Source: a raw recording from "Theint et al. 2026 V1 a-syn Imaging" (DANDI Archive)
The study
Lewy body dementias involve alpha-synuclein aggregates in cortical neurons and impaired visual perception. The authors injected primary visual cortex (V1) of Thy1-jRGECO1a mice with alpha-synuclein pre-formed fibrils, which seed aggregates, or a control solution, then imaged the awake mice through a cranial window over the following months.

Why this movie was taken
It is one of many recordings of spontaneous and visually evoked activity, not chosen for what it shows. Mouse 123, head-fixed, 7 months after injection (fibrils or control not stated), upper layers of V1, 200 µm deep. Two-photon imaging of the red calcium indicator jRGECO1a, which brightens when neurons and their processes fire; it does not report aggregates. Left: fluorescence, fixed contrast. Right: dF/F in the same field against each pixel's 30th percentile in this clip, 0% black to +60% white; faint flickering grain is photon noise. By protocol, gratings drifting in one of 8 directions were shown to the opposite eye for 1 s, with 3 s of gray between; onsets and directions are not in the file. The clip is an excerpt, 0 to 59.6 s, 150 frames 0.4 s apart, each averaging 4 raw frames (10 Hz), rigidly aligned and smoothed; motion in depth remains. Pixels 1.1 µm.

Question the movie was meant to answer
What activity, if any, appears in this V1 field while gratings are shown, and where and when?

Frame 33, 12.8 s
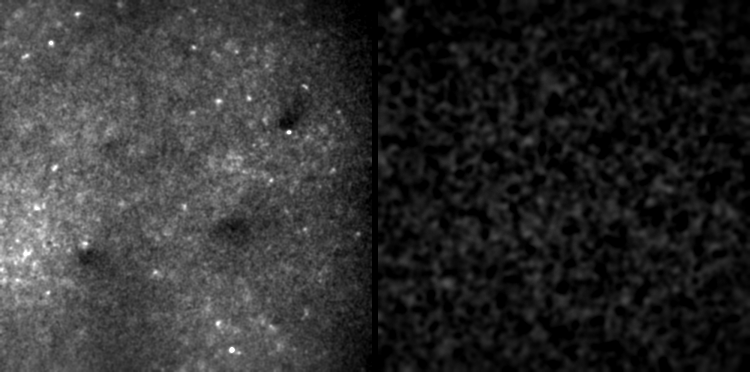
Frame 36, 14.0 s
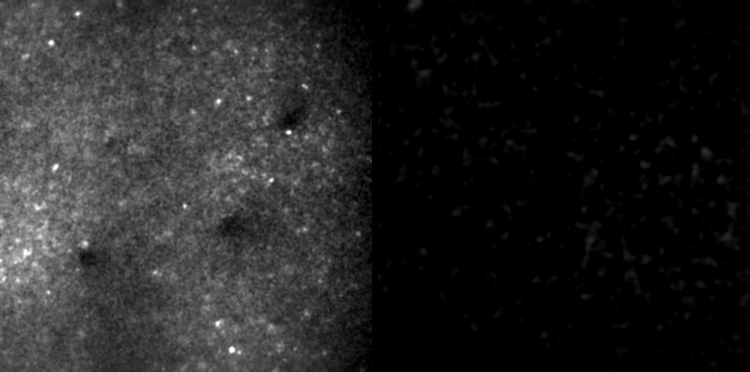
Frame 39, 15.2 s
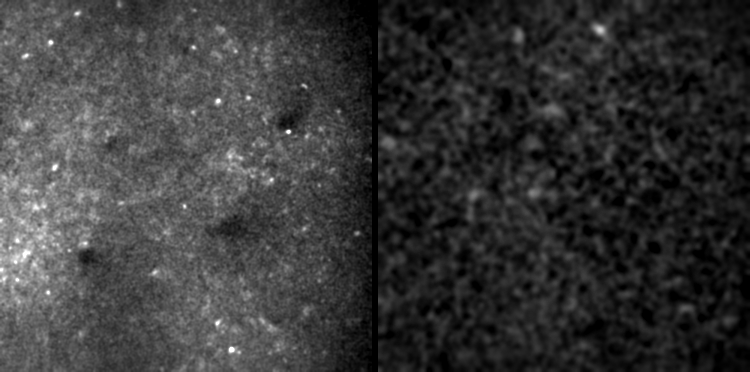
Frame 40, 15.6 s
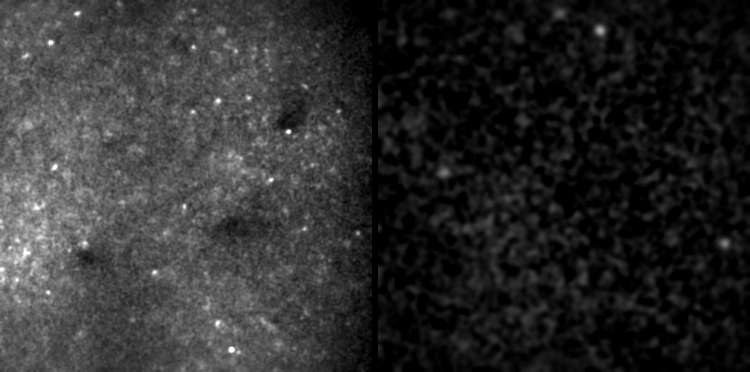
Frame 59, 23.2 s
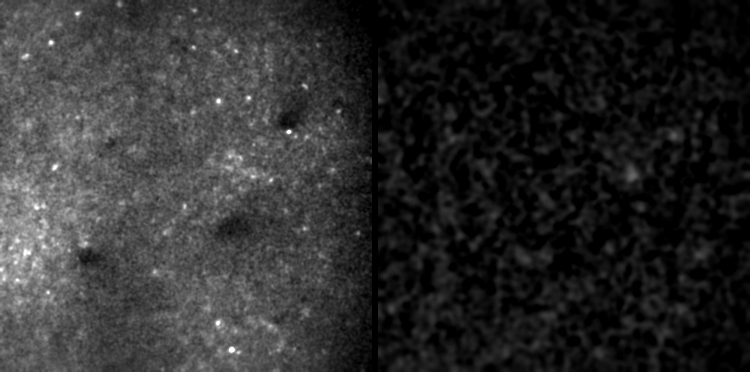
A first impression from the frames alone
A neighbouring pair lights at one point of a 4 s cycle while stimulus times are unknown. Seen: the sites light at 6.4, 10.4 and 30.4 s (strong) and 18.8, 23.2, 42.4, 46.8 and 50.8 s (weak). Modulo 4 s these fall at 2.4 to 3.2 s. The protocol shows a grating every 4 s. Inference: these are probably grating-driven cells, and the timing may allow stimulus phase to be recovered from a file that lacks it. The pair is silent in about half the cycles, as direction tuning or trial-to-trial failure would produce. The weak events are near the noise, and the pair was singled out after viewing.

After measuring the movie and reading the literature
Two neighbouring spots follow the grating clock
In one mouse's visual cortex, two small neighbouring spots brighten at nearly the same point of a 4-second cycle that also appears in all four grating recordings examined but in neither of two black-screen recordings, so they are probably ordinary responses to the gratings, although no record of the grating times exists to prove it.

What could not be done comes first. The file holds no grating times or directions, the rest of the recording is not available, and no black-screen recording of this same plane could be opened. So the cause is inferred, and direction tuning is untested.

What is seen: two compact spots, about 13 µm apart, brighten in the fluorescence itself. Of 21 frames in which either exceeds z 3, 20 lie between 2.0 and 3.6 s of a 4 s cycle; all 10 frames above z 5 lie at 2.4-3.2 s. Their best period is 4.02 s. Rolling each cycle independently gives p 2.4e-6, against 79 neighbouring pairs. Both halves of the clip give the same phase, 2.81 s, and removing frame-wide changes leaves p 6e-6. The first reader's timing is therefore right, and the weak events were informative.

Two parts of the description need narrowing. The spots share a phase but not their cycles: A passes z 3 in 7 of 15, B in 8, both in only 3. And silence in half the cycles depends on threshold.

The main control is the black screen. Field-level 4 s locking appears in 4 of 4 grating movies (p 0.0002 each) and 0 of 2 spontaneous movies (p 0.66, 0.28). Among the 40 most active sites, 25-40% lock with gratings and 2.5% without; in the main movie, quiet places lock at 6.7% against 37.5%. The proposed refuter, equal locking at random neuropil sites, is thus not met here for strong sites.

But it is not wholly absent. Quiet places taken together, negative-going signals, a small additive offset and a texture index also follow the 4 s cycle in grating movies. Diffuse neuropil activity, screen light or slight focus change may contribute, and I cannot separate them. They are percent-level and frame-wide, whereas the pair shows local rises of 0.3-0.8 in different cycles, hardly correlated with shift or focus. The field peak alone should not be read as cell responses.

Averaging makes the cycle exactly 10 frames, but the black-screen movies share it; there are no repeated frames.

The best account is ordinary grating-driven activity in two V1 cells or processes, about 90%. The hope of recovering stimulus phase is supported only for the period: other locked sites spread over 0.1-3.9 s, so onset is not fixed.

Such responses are known from Thy1-jRGECO1a V1 (PMC6181368), and partial responsiveness is usual (PMC7092962). The source paper could not be read. Nothing here bears on alpha-synuclein.

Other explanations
1. Chance plus selection after viewing: 2.4e-6 x 79 pairs is about 2e-4; best neighbouring pairs in spontaneous movies reach only 0.006 (of 97) and 0.0018 (of 88). About 2%.
2. Screen light or other frame-wide offset: a small 4 s offset exists in the main movie and a larger one in mice 122 and 284 (+12.7 and +4.3 counts at one phase). It can explain part of the field peak, especially in quiet places. It cannot make compact z 8-20 events at two sites in different cycles, and the pair survives regression. About 3% for the pair; possible for part of the field signal.
3. Motion or focus locked to the grating: in the main movie lateral shift is at most 0.3 px, 4 s p 0.054 (y) and 0.67 (x); the texture index is locked (p<0.001), but A and B correlate with shifts and focus only between -0.10 and 0.05. Motion in depth remains in the movie. About 4%.
4. Intrinsic 4 s rhythm or scanner periodicity: absent in both spontaneous movies with the same frame averaging. About 1%.
5. A and B are parts of one cell: low correlation argues against; about 10%, and compatible with visual drive.
6. Alpha-synuclein effect: treatment unknown, untestable.
PROCESSING: the dF/F panel is not needed; traces come from the fluorescence panel. Four-frame averaging makes one cycle exactly 10 frames and could alias a periodic artefact, but the spontaneous movies had the same averaging and show none. No repeated frames in any movie. Rigid alignment shifts are sub-pixel. The 59.6 s excerpt gives only 15 cycles and limits tuning; it cannot create the phase. One plane cannot tell soma from process.

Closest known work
Nearest opened: PMC6181368 (passages read), Thy1-jRGECO1a mice, two-photon of V1 layer 2/3, gratings in 8 directions, subsets of cells with tuned responses, single trials shown, half-decay 110-180 ms. Same: indicator, promoter, area, stimulus class. Different: lightly anaesthetised, stimulus times known, cell bodies segmented. Left as new: nothing biological; only that the 4 s period is readable from these unlogged files.
PMC7092962 (passages read): about half of superficial L2/3 neurons respond to gratings, weakly; agrees with partial responsiveness; different indicator and long stimuli.
PMC8643497 (keyword passages only): cortical dysfunction after alpha-synuclein seeding; the words grating and visual hit only its references.
PMC4974656 (not opened, abstract): weak clustering of similar tuning in mouse V1; the present pair is not shown to be co-tuned.
A search for recovering stimulus timing from neural data found nothing close; one search is weak evidence.

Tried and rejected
All results that went against the reading: field-wide event counts at 4 s were not significant in the main movie (p 0.08-0.12) and one spontaneous movie reached p 0.027 at one threshold. The population-mean fold is not significant in the main movie (p 0.11). Bright site C (309,136) does not lock (p 0.85). A and B share only 3 cycles. Negative-going signals and quiet places also lock in grating movies; quiet places individually at p<0.05: 6.7% main, 13.0, 22.3 and 12.0% in the others, nearly as many as all active sites in mouse 123 at 89 µm (14.2%). Negative-going signal of B alone has p 0.029. Focus index and offset lock in the main movie. In mouse 122 vertical shift is locked (p 0.003).
Withdrawn after the check: my earlier estimate that gratings start near 2 s modulo 4 s, and my earlier statement that light leak is excluded. The mean-brightness test was insensitive to it.

